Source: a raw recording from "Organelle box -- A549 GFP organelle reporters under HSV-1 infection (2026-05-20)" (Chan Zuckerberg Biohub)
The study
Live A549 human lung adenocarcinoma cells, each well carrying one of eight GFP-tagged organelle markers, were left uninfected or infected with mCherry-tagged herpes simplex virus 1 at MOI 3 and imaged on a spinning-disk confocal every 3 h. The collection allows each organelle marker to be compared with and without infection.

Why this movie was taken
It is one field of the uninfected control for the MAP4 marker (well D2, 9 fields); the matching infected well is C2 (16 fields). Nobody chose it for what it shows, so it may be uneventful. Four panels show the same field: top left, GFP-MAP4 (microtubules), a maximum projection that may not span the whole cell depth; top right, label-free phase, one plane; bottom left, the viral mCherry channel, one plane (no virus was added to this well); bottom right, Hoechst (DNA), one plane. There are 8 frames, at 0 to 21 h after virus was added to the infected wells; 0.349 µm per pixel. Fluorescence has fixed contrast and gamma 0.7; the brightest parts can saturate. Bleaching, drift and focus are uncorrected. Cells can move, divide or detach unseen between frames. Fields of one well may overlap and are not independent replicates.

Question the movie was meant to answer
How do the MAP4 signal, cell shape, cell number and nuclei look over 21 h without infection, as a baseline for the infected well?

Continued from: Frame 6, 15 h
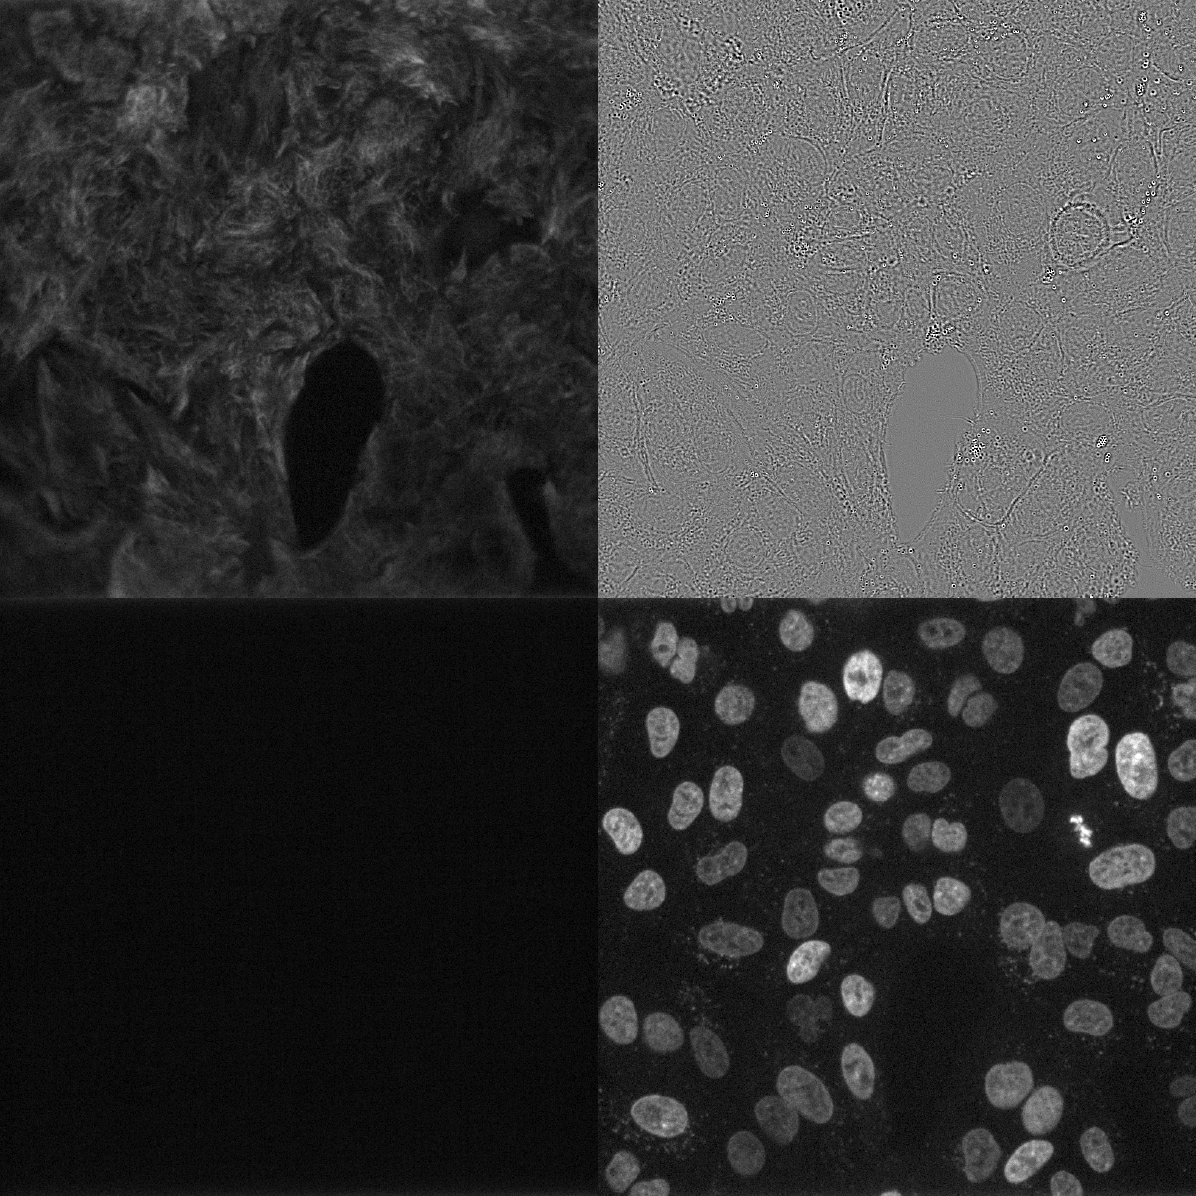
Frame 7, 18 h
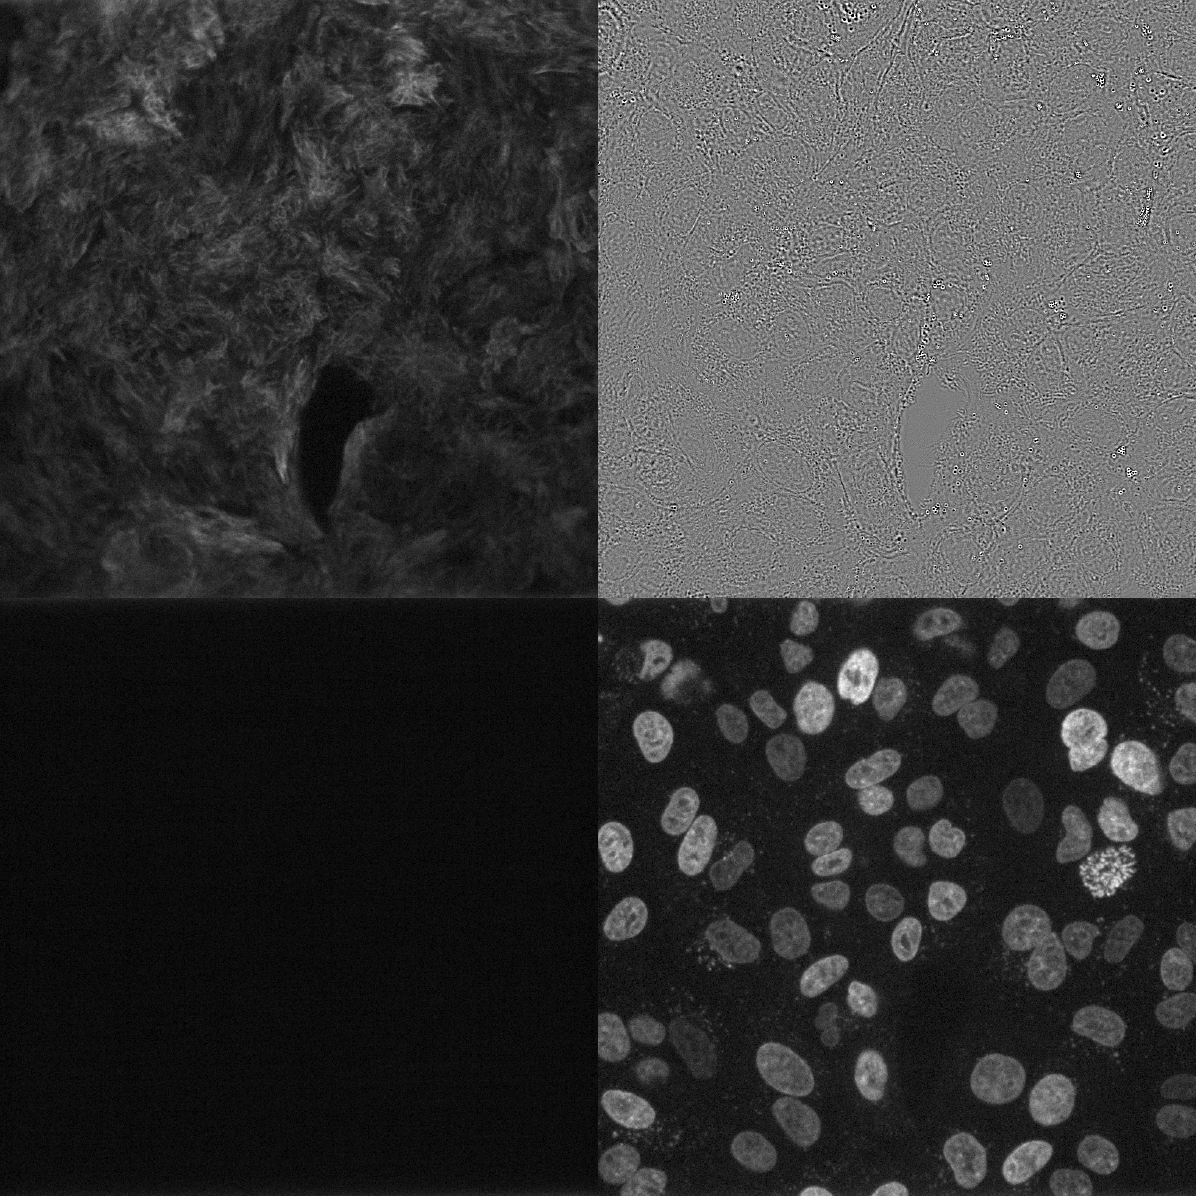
Division continues in the right part of the sheet, where neighbouring cells are at different stages. The cell with the chromosome bar at 15 h has divided: two smaller nuclei, one curved and one notched, lie near its former site, and the rounded phase outline is gone, so the daughters have probably respread. Beside them, the large neighbouring nucleus now holds discrete, bright chromatin threads within a rounded territory. That fits late prophase, probably driven by CDK1 and condensin; phase shows no clear rounding there yet. At upper left of centre, two smaller nuclei replace one, probably another division.

The right-hand gap has closed and the bay has lost about half its area, largely as cells advance from its right side. MAP4 bundles line its left margin, probably supporting elongated cells. MAP4 brightness and sharpness are nearly the same as at 15 h, with fibres still resolved, so this frame does not settle why the signal dropped. Persisting fibres still argue against general depolymerisation.

At far upper left, one nucleus is deeply indented around a cluster of Hoechst-positive specks, so packed organelles or a vacuole may be pressing on it; its partner is blurred, perhaps from stress or defocus. mCherry stays dark.

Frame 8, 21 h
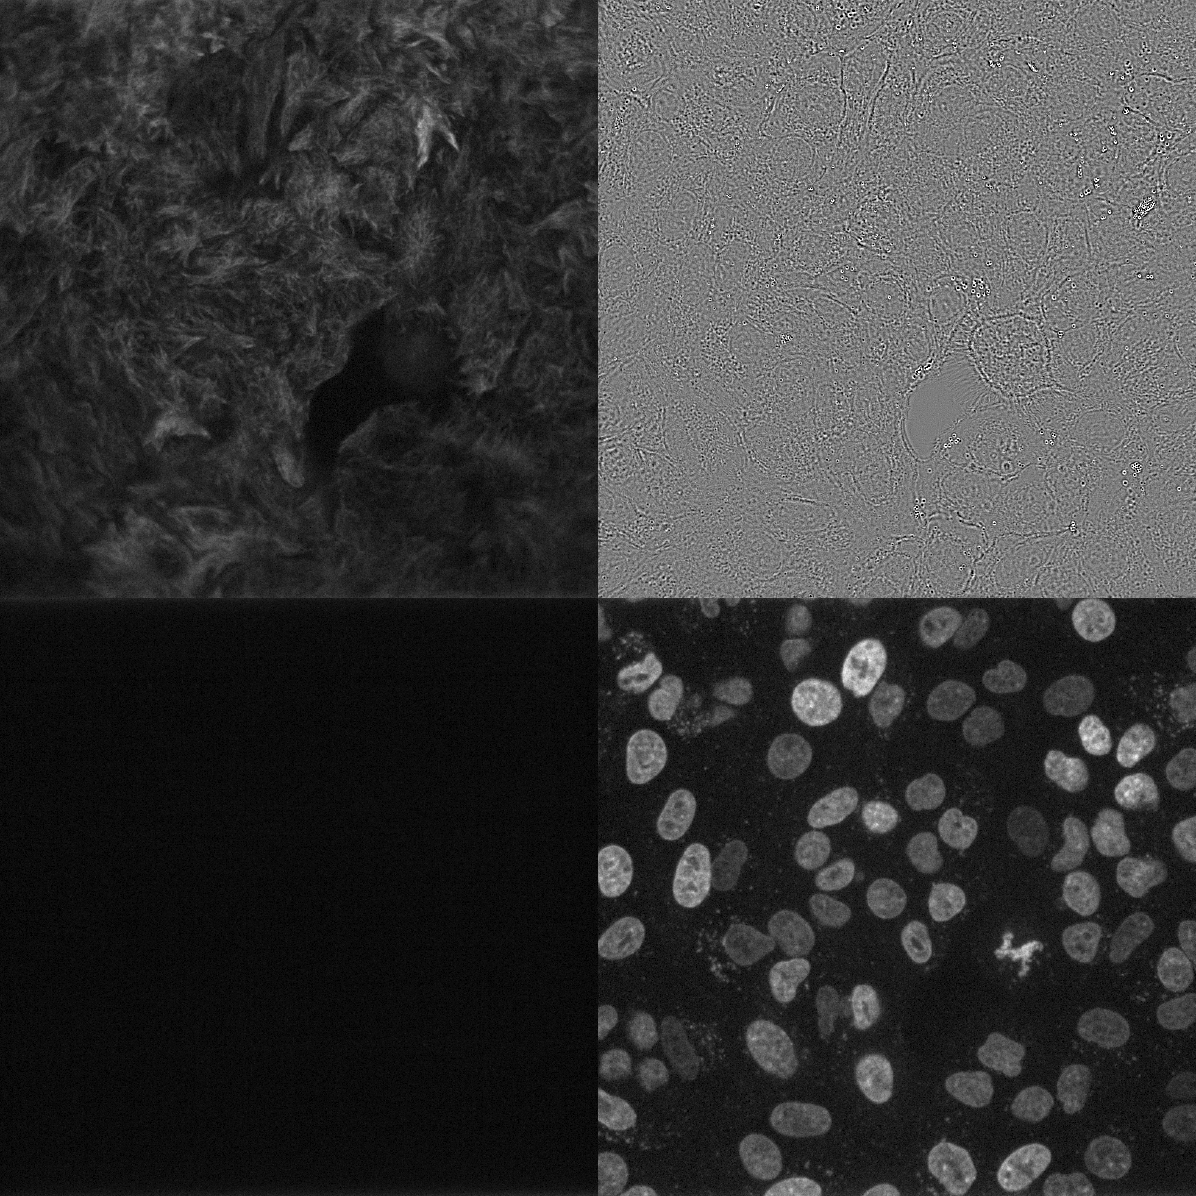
A burst of divisions has crowded the right half of the sheet, and a cell beside the bay is in mitosis. Two large abutting nuclei there give way to one branched, condensed chromosome mass inside a rounded phase outline. This was probably one binucleate cell whose chromosomes have pooled. The arms could mean a multipolar spindle, as extra centrosomes can cause, or simply prometaphase. MAP4 shows only a round haze there, so the spindle is unresolved. Fine lines reaching across the bay are probably retraction fibres, the adhesions left as the cell rounds.

At least five cells in the right half have probably completed division since 18 h. The late-prophase nucleus has become two interphase nuclei. Above it, two large bright nuclei are replaced by four of roughly half their size, and below the bay's right side two more large nuclei are replaced by four.

In phase the bay has shortened from its lower end; its wider MAP4-dark area includes the rounded cell. At upper left the blurred nucleus is now sharp, favouring defocus over stress. mCherry stays dark, so this baseline includes rounding, odd nuclear shapes and near-confluence without virus.

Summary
A549 cells hold together as an epithelial sheet while dividing and spreading into free space. Interphase microtubules, marked by GFP-MAP4, probably support transport and cell shape. At mitosis the cells round up, condense their chromosomes and separate them, then respread. At 0 h the sheet had open bays and one likely late division. By 6 h several mitoses were visible, a separate cell group had met the sheet, and cell-free area had fallen by more than a third. The large budded nucleus beside the bay gave two condensed masses with a cleft between them and a probable MAP4 aster at 9 h, and two interphase nuclei by 12 h. The remaining gaps kept narrowing; those at the left had closed by 15 h and the right one by 18 h. Daughter cells and advancing margins probably both contributed. Late divisions on the right added nuclei between 15 and 21 h, with at least five probable divisions after 18 h. At 21 h only a small bay remained, beside a rounded cell with branched chromosomes. Dense MAP4 networks were clearest at 9–12 h, but focus changes confound their brightness.

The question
This movie answers the question partly. Cell number and shape are answered best: nuclei in view rose from roughly 60 to about 90, and MAP4-dark free area fell from about 22% of the field at 0 h to 14% at 6 h, 6% at 12 h and 2% at 18–21 h, although migration across the field edge also affects counts. Nuclei stayed mostly intact and oval, with lobes, buds and mitotic condensation occurring without virus (0, 6, 15, 21 h). MAP4 stayed fibrous in interphase cells and faded to a haze in several rounded mitotic cells. Its loss at 3 h was focus. Its other rises and falls are probably largely focal too, because brightness and sharpness vary together and peak at different times, from 6 to 15 h, in other fields of this well. Intensity is therefore a poor baseline. mCherry stayed dark throughout. One field sampled every 3 h cannot give mitotic duration or well-to-well variation.

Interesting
1. Two large abutting nuclei stayed together from 6 h, probably from 0 h, to 18 h, then gave way to one branched chromosome mass at 21 h. A binucleate cell may be entering multipolar mitosis, which tetraploid cells are known to risk, more so when p53 is impaired (PMC3208627). Confidence is moderate for binucleate, low for multipolar. A membrane label, centrin and tubulin staining, and imaging every few minutes would test this.

2. Three neighbouring pairs of large nuclei in the right part of the sheet, in place at 12 h, each became about four nuclei by 21 h. Two pairs can be followed from 0 h, with blur at 3 h, and the third from 6 h. Within two pairs both cells divided between 18 and 21 h. They may be sister cells with inherited cell-cycle timing. Confidence is low to moderate, because chance or a shared local cue is possible. Lineage tracking with a FUCCI reporter, compared with unrelated neighbours, would test this.

3. Clusters of Hoechst-positive specks lie beside some nuclei, clearest at 12 and 21 h; at 18 h one cluster sits in a deep nuclear indentation. Similar specks appear at 0 h in other uninfected fields and in a field of the infected well before mCherry rises, so they should not be scored as an infection effect. They could be dye in lysosomes, mitochondrial or cytosolic DNA, or mycoplasma, which degraded host DNA can mimic (PMC12270630). The specks are fairly certain, their identity is not. LysoTracker, DNA antibody with a mitochondrial marker, and mycoplasma PCR would separate these.

